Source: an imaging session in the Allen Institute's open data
# A thin fast band and a slow upper layer in the visual cortex of a running mouse

When a picture flashes in front of this mouse, its primary visual cortex does not answer as one sheet. At 165–204 µm below the surface, a thin band of neurons marks the picture's appearance and disappearance, each in about 50 ms. Just 40 µm deeper, such cells are about a third as common, and activity falls sharply when the animal stops running. Nearer the surface, the commonest response to a repeated picture takes more than 200 ms to get going. A change of picture adds an early response in that upper population.

The mouse is in training to report such changes, and its score is poor. Yet its cortex signals nearly every one. About two fifths of its misses are answers that come just too late, partly because it runs very fast and brakes before it licks. On most of the rest it does not lick at all.

## The circuit and the experiment

In the textbook circuit, signals from the eye pass through the thalamus to layer 4 of the cortex, then up to layers 2 and 3 and down to layer 5. Inhibitory neurons shape each step.

This session followed 3,889 neurons in one adult female mouse, at eight depths from 44 to 322 µm, under a patch of cortex 400 µm wide. Excitatory and inhibitory neurons alike carried the calcium indicator jGCaMP8s, confined to the cell body, so the two cannot be told apart. Activity is given as fractional change in fluorescence (ΔF/F).

Cell bodies were sparse at 44 µm, small and crowded at 204–243 µm, and larger again at 322 µm. I read this as a descent from the edge of layer 1, through layers 2/3 and 4, to perhaps the top of layer 5. These depths are shallow for those layers, so the findings are stated by depth.

For an hour the mouse saw one of eight natural images flashed for 250 ms, with 500 ms of grey between flashes. The image appeared at least ten times and then changed, and a lick 150–750 ms after the change earned water. Licking too soon postponed the change. There were 4,803 flashes and 266 changes, eight of them with free water. Five minutes of grey came before and after the task, and a short film, shown ten times, ended the session.

Each cell was sampled only every 105 ms, but the samples fell at different moments in different flashes, which reveals much finer timing on average. Stray light from the screen showed that all depths shared the same alignment, and that response times may be about 8 ms longer than stated. That light dipped during all eight images, so each flash probably also dimmed the screen.

## A fast band marks both ends of the flash

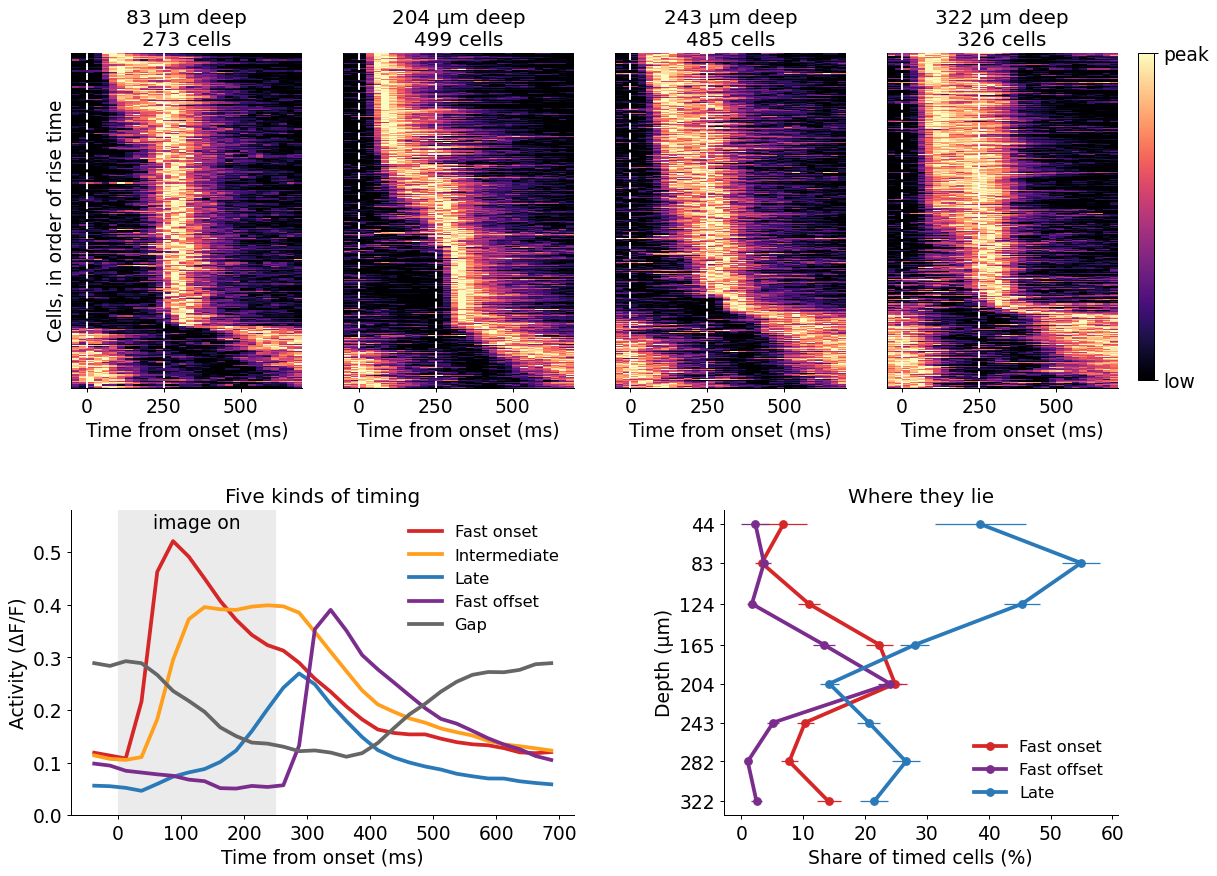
Of all the neurons, 2,674 (69%) followed their best image with a time course reproducible enough to be timed, against about 0.1% when flash times were scrambled. A cell's rise time, the moment it reaches half its peak, typically agreed within 15 ms between independent halves of the trials. The upper panels order cells by one half and show their activity in the other, with dashed lines bounding the flash.

Five kinds of timing are convenient to name, though they grade into each other. There were 376 fast onset cells, with a median rise at 48 ms, 745 intermediate cells at 88 ms, and 747 late cells at 215 ms. Another 222 were fast offset cells, rising 45 ms after the image vanished. The remaining 584 rose during the grey gap.

The fast cells were concentrated in depth. At 204 µm, 25% of timed cells were fast onset cells and 24% were fast offset cells. At 243 µm the shares fell to 10% and 5%, and at 83 µm they were 3% and 4%. Fast onset cells grew commoner again at 322 µm, so the offset response is the band's clearest mark. Three quarters of all fast offset cells lay at 165 or 204 µm. They were tightly aligned in time, the middle half rising within 15 ms of each other. The band appeared in all four quarters of the field, and among dim and bright cells alike.

Onset and offset responses were often two sides of one cell. In the band, a third of the fast onset cells also gave a sizeable offset response, usually to a different image. Their onset and offset preferences tended to be opposed (correlation about −0.3). A receptive field with separate light and dark regions would behave this way, because removing one pattern resembles presenting its opposite. Together with the short, matching delays, this suggests direct drive from transient thalamic neurons.

The surprise is how thin the band is. The equally small cells at 243 µm mostly rose more slowly and stayed active through the flash. Among cells that rose around the time the image was on, the median rise was 70 ms at 204 µm and 105 ms at 243 µm. It shortened again to 81 ms at 322 µm. My guess is that the input zone has two tiers, a transient one above a sustained one.

## Upper cells answer repeats late and changes early

At 83–124 µm, half of the timed cells were late cells (283 of 566). Their median rise came at 222 ms and their peak near 290 ms. This looks like a response to the image vanishing, but it comes too soon: 80–90% were halfway up while the image was still on.

The late wave carried the identity of the picture. It measured about 0.21 ΔF/F for a cell's best image and 0.04 for the others. Its timing (216–221 ms) held throughout the session and during steady running. It also survived full subtraction of the glow from surrounding tissue.

A delay of some 170 ms behind the fast band is far too long for a synapse or two. One guess is that the first volley recruits inhibition, and the upper cells escape as it fades. Electrode recordings in other mice show that familiar gratings evoke a brief peak followed by suppressed firing, deepest at around 140 ms (Hayden and colleagues, 2023). Delayed feedback from other areas is another candidate. Because every flash had the same length, a learned anticipation of its end is also possible.

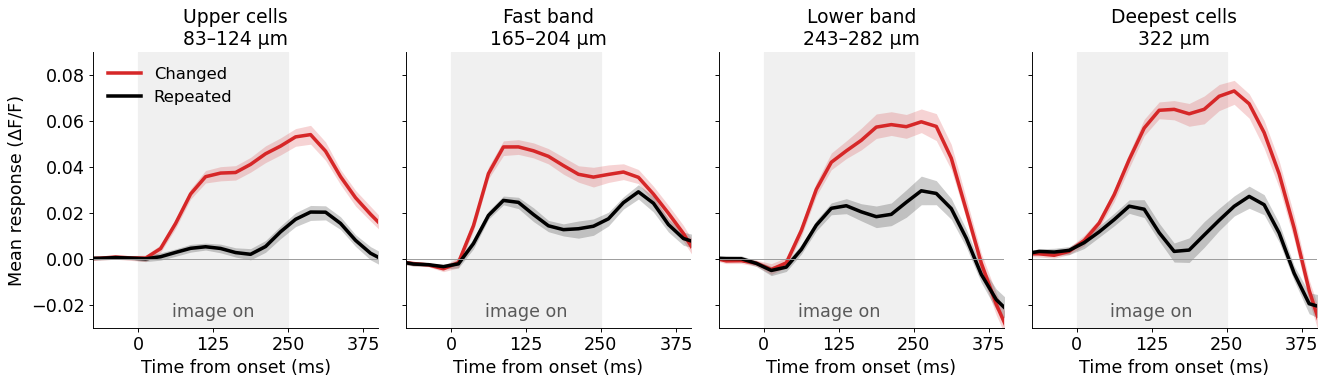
A change of image filled in the missing early response. The figure compares changes with the repeats just before them, so both curves contain the same images. Between 50 and 175 ms, the average upper cell gave only 0.004 ΔF/F to a repeat, but 0.031 to a change. The fast band responded clearly to both, with 0.021 and 0.047. A change likewise doubled the early response at 243–282 µm and roughly tripled it at 322 µm.

The share of upper cells with a significant early response to some image rose from 8% on repeats to 26% on changes. In the fast band it rose from 24% to 38%. The upper late cells gained an early shoulder, so their average response reached half its height at 163 ms instead of 216 ms, but its peak stayed near 290 ms. They supplied only a quarter of that layer's extra early activity.

Two results argue against calling the upper layer the source of the change signal. The difference appeared at 50–75 ms at all four levels, with none clearly leading, well before braking began at 150–180 ms. The amount added was also similar throughout, 0.02 to 0.04 ΔF/F. The upper population stands out because it starts from almost nothing, and its flat average partly reflects some cells rising while others fall.

The likely mechanism is adaptation. On that account, synapses used by the repeated image weaken, and a different image arrives through rested ones. Modelling of this task favours it (Hu and colleagues, 2021). If upper cells sit further from threshold, the same extra input would turn near silence into a clear early response.

## The grey gap still holds the picture

Gap cells made up 22% of timed cells, and 34% at 282 µm. Their activity fell during the flash and climbed again on the blank screen, from 0.14 to 0.28 ΔF/F. A fading calcium signal cannot climb, so this is fresh activity.

It was also specific. The same cells stayed below 0.1 in the gaps after other images and during minutes of continuous grey. In the last 250 ms before the next flash, the whole population identified the preceding image on over 99% of held-out trials, where chance is one in eight. Estimated spikes, which discount lingering calcium, still gave 96%. In those spikes, a gap cell's image preferences in the gap and the flash were unrelated (median correlation 0.02).

Inhibitory VIP neurons are known to ramp up between familiar images in this task (Garrett and colleagues, 2020). The gap cells here seem too numerous and too deep to be mainly of that type. They more resemble a rebound or an afterimage. Brief gratings leave a delayed, pattern-specific reactivation in mouse visual cortex (Funayama and colleagues, 2015). That may be a different phenomenon, since it shared the early response's preference and was not evident after flashes longer than 200 ms.

The evidence for a longer memory is weak. On 41 changes after which the mouse kept running for several flashes, the old image's pattern persisted at 46%, 23% and 10% of its strength over the next three gaps. In estimated spikes, however, only 19% remained in the first gap, no more than in cells driven by the flash itself. Nothing here shows that the mouse uses this trace.

## Stopping quiets the cells just below the fast band

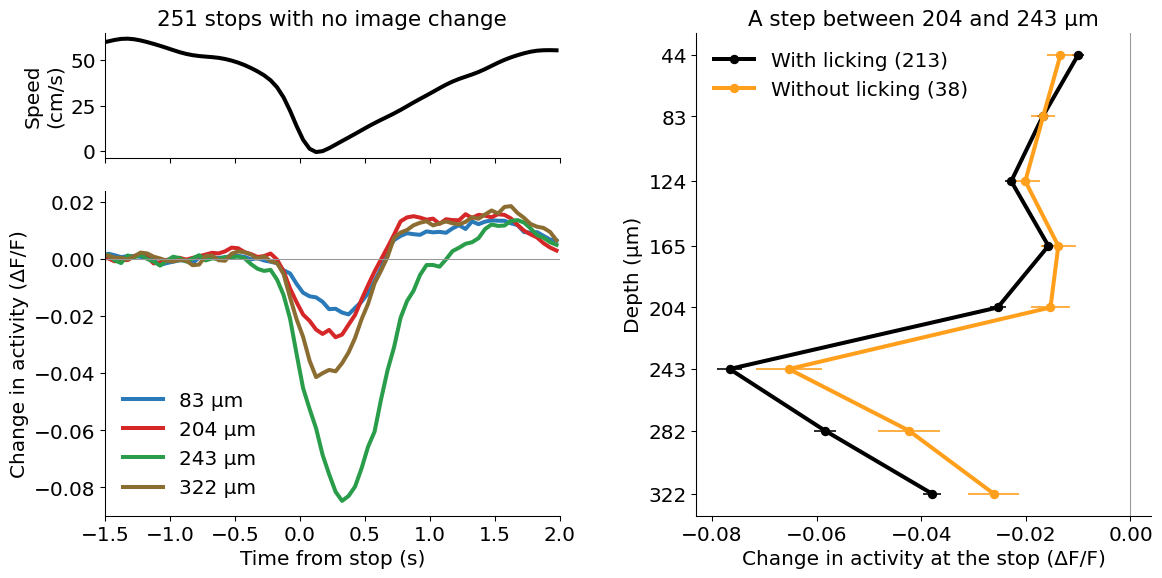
The mouse made 251 abrupt stops with no image change nearby, most of them to try a lick. Average activity fell at every depth, relative to what the same image evoked during running. From 44 to 204 µm the fall was 0.011 to 0.024 ΔF/F. At 243 µm it jumped to 0.075, about four fifths of those cells' mean signal above baseline. It then eased to 0.056 at 282 µm and 0.036 at 322 µm.

At 243 µm, 67% of cells were significantly suppressed and 5% excited. At 204 µm, 44% were suppressed and 22% excited. Random moments during running gave about 1% in all. The step in the effect of running therefore falls at the same depth as the step in response timing.

The upper cells' fall was small mainly because they had little activity to lose. At 83–124 µm they lost just over half of their estimated spikes, much as cells at 243 µm did. Cells at 204 µm lost a third or less, so the fast band was relatively spared.

Licking does not explain the step, since 38 stops without a lick gave the same profile. Nor does the mix of timing classes: late cells alone lost 0.063 at 243–282 µm and 0.023 in the fast band. In the 54 seconds of longer standstills, cells at 243 µm stayed down by 0.067, whereas those above were close to their running level.

Movement of the brain is the obvious rival. Cells at one edge of the field did dim sharply at stops, but the step remained without them. A given cell also lost more when the current image was one that drove it well. At 243–282 µm the loss was about 43% of that extra drive, and elsewhere it was 28–35%. That looks like a change in gain. The one seven-second pause on a grey screen produced no fall at 243 µm. A shift of gaze or pupil size at each stop remains possible, as these data include no eye measurements.

Running is known to strengthen responses in the visual thalamus (Aydın and colleagues, 2018), so the lower cells may inherit a thalamic input that sags when the animal halts. That study, though, found the largest effect in a class of transient cells, whereas here the more transient band was the less affected.

## The cortex signals changes that the mouse misses

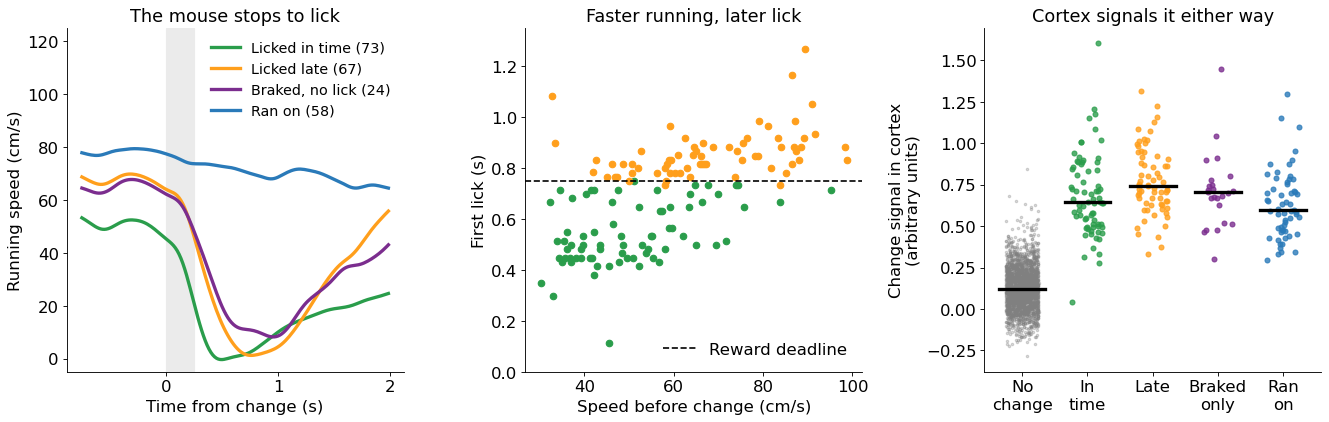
By the task's rules, the mouse caught 92 of 258 scored changes (36%) and licked on 5 of 34 sham changes (15%). It also cut short 279 of its 579 trials by licking too soon. It ran for 92% of the hour, its median speed was 53 cm/s, and 99% of its licking bouts began at under 10 cm/s. Its answer was to brake, then lick.

The figure shows the 222 changes that arrived while it was running above 30 cm/s. Each extra 10 cm/s went with a 69 ms delay in the first lick and an equal delay in stopping, so the typical lick missed the deadline at speeds above about 67 cm/s. Over all scored changes, success fell from 63% in the slowest quarter to 3% in the fastest. The fastest trials fared worst in every third of the session.

Of the 166 misses, 64 had a first lick within about a quarter second after the deadline. These were real responses. During running, a first lick fell in that interval on 27% of changes but on only 0.9% of repeats.

Braking explains about half of this lateness. On 96% of late trials the mouse was below 10 cm/s before the deadline, typically at 0.48 s, against 0.30 s on successful ones. It then took about twice as long to lick, 0.39 s against 0.20 s.

Another 96 misses drew no lick within 1.5 seconds, including 41 of the 65 fastest trials, so fast running may also mark a less engaged mouse. Licks within 1.5 seconds of a change fell from 86% in the first third of the trials to 40% in the last, as the mouse ran faster and presumably grew less thirsty.

The cortex distinguished changes whatever the outcome. A weighted sum of the cells' activity between 40 and 145 ms separated changes from repeats on held-out trials with a score of 0.985, where 0.5 is chance and 1 is perfect. Activity just before the flash gave 0.52. The score was 0.98 for rewarded changes and 0.99 for the 58 that the mouse ran straight through.

The signal's size bore no dependable relation to whether the mouse braked (correlation about 0.1 after allowing for image, speed and time). When it braked for a repeat, the cortex showed no false change signal (score 0.48). Its errors therefore probably arise mostly beyond this patch of cortex, in deciding and in acting.

## Neighbours differ, and few cells ignore the screen

Position said almost nothing about which picture a cell preferred. Cells 20–40 µm apart in one plane shared a favourite image 13.8% of the time, against 13.1% for cells more than 200 µm apart. The correlation between their preferences across all eight images fell from just 0.027 to 0.002 over that distance. For cells stacked 40 µm above one another it was about 0.02, and at 80 µm or more it averaged 0.002, so there was no sign of a column.

Shared fluctuations from trial to trial were weak too, falling from 0.021 between neighbours to 0.010 between distant cells. Similarity of timing did not vary with sideways distance. This fits the intermingled arrangement known in rodent visual cortex, where adjacent cells select different features from a shared region of the visual field.

Only about 2% of the neurons (50 to 98, depending on the criterion) showed no locking to the flashes, no image preference and no reliable response to the film. They lay almost entirely near the surface. On the larger count they made up 20% of cells at 44 µm and 3–6% at 83–165 µm, but only 4 of the 2,060 cells below that. The film alone showed the same gradient, by a fairly strict test driving 46% of cells at 83 µm and 92% at 322 µm.

These unresponsive cells had few large calcium transients. About half changed their signal slightly when the mouse stopped, though brain movement could do that too. Some of the shallowest may be layer 1 inhibitory neurons concerned more with the animal's state than with the picture. Others may be waiting for a pattern that was never shown. Their share is probably an underestimate, because thousands of flashes expose very small responses and wholly silent cells are easily overlooked.

All of this comes from one hour in one mouse. The result most worth seeking in others is the boundary between 204 and 243 µm, where fast, transient cells give way to sustained cells that lose far more activity when the mouse stops.

